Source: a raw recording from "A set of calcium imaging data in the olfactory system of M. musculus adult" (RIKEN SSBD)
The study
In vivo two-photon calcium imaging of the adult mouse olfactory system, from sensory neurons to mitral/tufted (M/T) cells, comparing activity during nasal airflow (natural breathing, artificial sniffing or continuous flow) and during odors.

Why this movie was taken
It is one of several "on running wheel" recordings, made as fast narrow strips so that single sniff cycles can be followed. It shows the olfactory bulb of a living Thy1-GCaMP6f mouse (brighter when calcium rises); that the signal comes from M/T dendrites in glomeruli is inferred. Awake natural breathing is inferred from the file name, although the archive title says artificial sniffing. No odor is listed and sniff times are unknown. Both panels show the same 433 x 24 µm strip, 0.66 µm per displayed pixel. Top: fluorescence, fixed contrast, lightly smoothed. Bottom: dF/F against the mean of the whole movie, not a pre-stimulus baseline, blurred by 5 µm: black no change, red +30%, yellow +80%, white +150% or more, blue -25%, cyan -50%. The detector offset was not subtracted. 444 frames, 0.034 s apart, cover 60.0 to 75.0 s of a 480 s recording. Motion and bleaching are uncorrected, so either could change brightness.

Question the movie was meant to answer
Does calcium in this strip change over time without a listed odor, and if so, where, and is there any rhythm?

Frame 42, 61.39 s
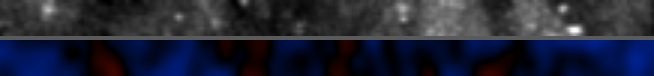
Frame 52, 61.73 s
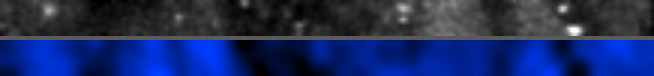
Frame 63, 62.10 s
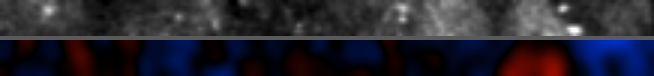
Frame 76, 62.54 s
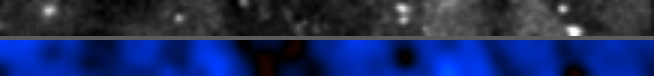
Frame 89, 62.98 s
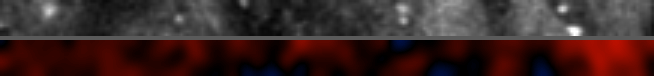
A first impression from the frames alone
Dim middle tends to move weakly opposite to the active glomeruli. The notes say only that the dim middle changes least. In the contact sheets its small patches often have the opposite sign. They are slightly positive when the neuropil is low (61.25, 61.69, 62.54, 65.99, 70.90, 74.90 s) and slightly negative when the neuropil is raised (62.98, 63.42, 67.28, 68.97, 72.43, 72.83 s). Interneurons in active glomeruli could suppress M/T processes in the gap, or spontaneous firing there could be released during quiet. A detector or amplifier undershoot beside bright neuropil along the scan line, or noise in dim pixels, could mimic this. The unsubtracted offset shrinks dF/F but cannot by itself reverse its sign.

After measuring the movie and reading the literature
Dim gap follows its bright neighbours, not opposite
The dim stretch between glowing regions of a mouse's smell centre brightens and darkens together with its neighbours, only more weakly, and the small opposite-coloured patches are about as common as noise in a dim area would produce.

Tests that cannot be run come first: blocking GBA receptors, imaging a non-biological bright object, and seeing raw detector counts. The files are offset, smoothed 8-bit displays, so the mechanism is untested. The sign of the change can be tested.

The claim was that a dim stretch between active domains in an awake mouse's olfactory bulb moves weakly opposite to them. It does not. With the display gamma undone, and the motion episode near 69.4 s left out, the stretch correlates at +0.70 to +0.88 with every domain tested, and 0 of 218 columns are negative. Against the domains' mean r is +0.87 (0.81-0.90), peaking at zero delay, at half the fractional size. It is positive in 13 of 13 two-second windows and without the 62.7 s burst. The whole gap is raised in 108 of 115 frames with raised domains and lowered in 117 of 117 with lowered domains.

The reader's patches do exist. At the listed times 6-55% of gap pixels have the opposite colour, and at 63.42 s slightly more than half do; yet the whole gap had the domains' sign at 11 of 12 times. Over the movie 18% and 10% of gap pixels are opposite in high and low frames, within what positive coupling plus the pixels' own noise gives, 13-20% and 7-15%. Blurring dim noise and comparing with the whole-movie mean can therefore produce the patches, and picking frames can make them look consistent.

Measurements against this reading are small. Four of 228 gap pixels have r of -0.06 to -0.13, three of them at the upper edge, where a pair follows sideways shift. The 63-65 s window reaches only 0.22, when the domains vary little. Inner columns 83-88 couple least (+0.56). No domain has a reliably negative coefficient. The test would have noticed an opposite signal of 10% of the domains' change, if not masked.

In 3 of 3 other movies dim columns also follow bright ones with no negative column. Opposite-pixel fractions lie within the null in 5 of 6 tests; one is above it, 7.9% against 1-6%.

Display smoothing reaches about 3 native pixels, too little to carry light across the gap. Scattered or out-of-focus light, the known contamination in PMC5823956, could supply part of the positive signal and hide a small opposite one. The likely source paper was not available. Nothing here is new: shared activity in a dim place.

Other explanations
Lateral inhibition or released firing in the gap (about 0.02). Decisive test, GABA block, cannot be run. For: a small opposite signal could hide under larger shared light; coupling is weakest at columns 83-88. Against: r=+0.87, no negative blurred slope, no regression interval below zero.
Detector or amplifier undershoot (about 0.01). Dark stretches on both sides of bright tissue correlate at +0.79 to +0.93; a non-biological bright object was not available as a test.
Motion. Explains the edge pixels (shift r=-0.43) and the 69.4 s patches; small elsewhere (sd 0.07 and 0.15 native pixels).
Display clipping: 0.2% of values overall, at most about 1.4% in gap column groups.
Scattered or out-of-focus light as the source of the positive gap signal: plausible and not separable here. The display smoothing reaches only about 3 native pixels (noise correlation 0.68, 0.26, 0.10), so it cannot carry light across the 19-pixel gap.

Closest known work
Nearest: PMC5823956 (FISSA; opened in passages). Out-of-focus neuropil light contaminates two-photon signals, and subtraction can create negative transients. Same: weak regions may inherit a positive copy of neighbours. Differs: cell bodies, and no subtraction was done here. 
PMC3610170 (Blauvelt et al. 2013; passages): global fluctuations of M/T activity in awake mice, predicted by sniffing; it also mentions inversely related mitral and granule cell activity. Differs: odor-evoked, whole field. 
PMC7378796 (passages): sniff-locked GCaMP6f signals with neuropil subtracted. Differs: somata and glomeruli. 
PMC13116878 (passages): glomerulus-specific basal activity, darkest image spot used as background. Differs: slow basal levels. 
Left as new: nothing.

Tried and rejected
Fast opposite signal only: high-passed gap correlations stay +0.63 to +0.84 with the domains. Delay: positive at all 13 lags. Single burst: 0.86 without it. One half only: both halves positive, 0.65-0.82. Small patches: lowest 3x3 patch -0.07, at the upper edge dot. Opposite to one domain after the others are accounted for: no interval below zero in 20 coefficients. Smoothing spreading neighbours' light: reach about 3 native pixels. Undershoot by side: none. Two scripts failed on errors and were rerun.

